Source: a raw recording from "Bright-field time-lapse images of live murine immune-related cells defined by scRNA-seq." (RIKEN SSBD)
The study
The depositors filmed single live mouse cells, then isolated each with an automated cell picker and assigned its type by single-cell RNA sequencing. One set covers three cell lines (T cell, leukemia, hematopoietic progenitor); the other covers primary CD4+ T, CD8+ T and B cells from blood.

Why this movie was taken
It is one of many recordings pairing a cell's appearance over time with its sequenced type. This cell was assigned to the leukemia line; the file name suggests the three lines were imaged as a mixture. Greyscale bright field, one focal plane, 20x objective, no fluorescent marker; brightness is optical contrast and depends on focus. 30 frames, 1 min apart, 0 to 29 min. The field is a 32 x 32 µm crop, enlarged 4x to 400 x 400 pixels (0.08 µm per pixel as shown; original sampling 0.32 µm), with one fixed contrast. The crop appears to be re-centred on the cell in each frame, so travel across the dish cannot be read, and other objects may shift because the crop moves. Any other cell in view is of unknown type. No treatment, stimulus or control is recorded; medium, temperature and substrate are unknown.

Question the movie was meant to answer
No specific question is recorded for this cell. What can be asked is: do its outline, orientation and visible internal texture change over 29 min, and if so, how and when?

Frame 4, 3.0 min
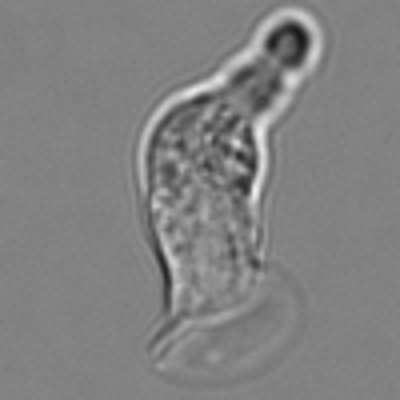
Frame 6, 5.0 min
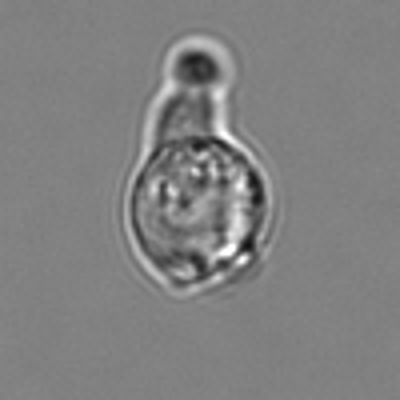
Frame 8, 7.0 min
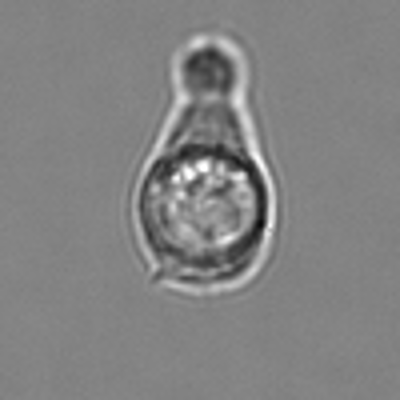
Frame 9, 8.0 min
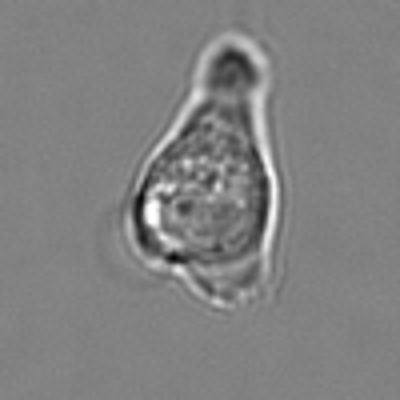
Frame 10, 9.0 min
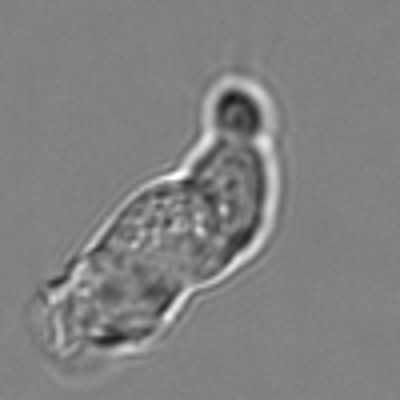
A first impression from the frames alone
Granular cytoplasm may ball up inside a longer clear envelope, rather than the whole cell rounding. Seen: at 1 min a nearly complete circular rim encloses the granules, while a clear cone ahead and the stalk behind remain inside the same continuous outline. At 7 min a dark-rimmed sphere sits inside a smooth teardrop outline, with a clear stalk behind and a thin crescent ahead. Granules are largely confined to the sphere. Inference: contraction may gather the nucleus and granular endoplasm into a ball and leave organelle-poor cortex-lined compartments at both ends. That would differ from ordinary whole-cell rounding and would explain why the uropod survives each rounding. The plainer alternative is a thick sphere overhanging flatter front and rear parts; one focal plane cannot separate the two.

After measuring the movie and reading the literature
The inner ball may be a tall body
In four of 30 frames, a crawling mouse leukemia cell shows a ring that looks like a ball of granules inside a longer clear cell; the ring could simply be the edge of a tall, rounded body above a lower front and tail, and this single-plane film cannot exclude an inner shell.

The test that would decide this, a z-stack with membrane and actomyosin markers, is not possible here, and the optical test I could run does not separate the two readings. What follows concerns one cell.

Seen: at 1, 5, 7 and 11 min, 4 of 30 frames, a circular rim 9-10 um across lies inside a longer outline with a knobbed tail. It is complete or nearly so in three; in the fourth (11 min) about half is traceable. Its contrast exceeds the strongest interior texture in only one frame at the rear and one at the front. In all four, outlined area drops by 11-22% from the frame before and rises afterwards, so the cell becomes compact.

Untested: cause and mechanism. The plain reading is a tall body standing above a lower front and tail. The rim has the same radius as the free edge in all four frames, and at 1 min the edge halo visibly crosses the clear cone. Simulated bodies with no inner boundary give such arcs, weak or strong depending on the height at which front and tail lie. Simulated inner shells span the same contrasts. No single geometry was fitted to strong rear and weak front arcs together, and 7 min tapers almost smoothly. Focus relief was measured only from 18 to 23 min, not in the compact frames.

If granules were pulled from the tail into the ball, tail texture should fall. Stalk/body texture is 0.65 in four compact frames, 0.70 in 24 others (p=0.29), or 0.68 in 18 without defocused ones (p=0.67); stalk texture alone is unchanged (p=0.64). Body texture is somewhat higher in compact frames (p=0.17), the direction gathering predicts. Four frames leave little power.

Could the imaging have produced it? Yes: projecting a tall body and a low front into one bright-field plane is itself the leading explanation (0.70), and focus changes rim width. Enlargement or re-centring would not make it come and go. An inner shell gets 0.15.

None of five other movies shows the arrangement, but none has a comparable tailed cell, so nothing is claimed for leukemia cells in general. The record is silent on shape. The nearest opened paper reports contraction-extension cycles of mouse T cells in 3D, with uropod retraction; what is left is an unexplained ring in one cell. That the tail survives rounding needs no inner envelope; a thin attached rear would also remain (inference).

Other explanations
1. Cortical shell around balled granular endoplasm inside the plasma membrane (the first reader's idea): about 0.15. For: simulated shells reproduce the arc contrasts; smooth taper at frame 8; body texture slightly higher in compact frames. Against: no loss of stalk texture (p=0.29-0.67, n=4 compact frames); rim radius equals the free edge, though a shell just under the membrane would do the same. No marker.
2. A denser nucleus or granule mass without a shell: about 0.10. For: a denser ball in an envelope also makes an arc in simulation (0.17-0.25 against a free edge of 0.63-0.96). Against: such arcs are weaker than most observed; the ball spans the cell's full width. Nuclear edge not identified.
3. Focus fringe or processing alone: about 0.05. For: uniform bodies give strong central fringes at exact focus in simulation, and rim thickness varies between frames. Against: the arc is absent a minute later under the same processing and follows the shape change.

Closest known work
Nearest opened: PMC9090490, mouse CD8 T cells in 3D matrix by lattice light-sheet: shape oscillates about every 100 s with front-widening and uropod retraction. Same: contraction-extension in a polarised lymphoid cell. Differs: true 3D surfaces, another cell type, no inner ball in the passages read. Left as new: only the appearance of a ring in one leukemia cell, whose cause is untested.
PMC9763939 (opened): confined leukemic B cells with uropods that contain endocytic vesicles; a uropod need not be organelle-free. No ball.
PMC4328143 (opened): pear-shaped stable-bleb cells; there the ball is the protrusion.
PMC13064307 (opened): coronin-null Dictyostelium, F-actin-rich clear front without ER; no rounding event.
PMC2808253 (opened): T-cell uropod and blebbing; no ball.
Abstracts only: PMC7817837, PMC4522647. Recalled, not retrieved: Walker carcinosarcoma work on compartments separated by detached cortical actin, the nearest lead for the shell idea; one search did not find it. Literature coverage is limited to openly licensed text.

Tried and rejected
First-draft claim that front arcs imply a front 35-50% of ball height: withdrawn. By the thin-object curve they span about 25-60%, and the beam-propagation model gives other values. Thin-object simulations suggested rear arcs in frames 2 and 6 were too strong for overhang; with the parts placed low this objection weakens. Simulations assume index, aperture and shapes, and ratios near exact focus are unstable (up to 3.28), so they show sufficiency only. Volume of revolution rejected (includes halo, assumes round sections). Frame 18 left out of the texture comparison (defocused). Wide rear sectors of a check replaced by narrow ones. Rear-end halo was measurable in few frames; of frames 19-24 only 20 and 21 (+53). The outline misses part of the faint front sheet, so areas are underestimates, and this could bias the area change if the sheet's visibility changes with shape.

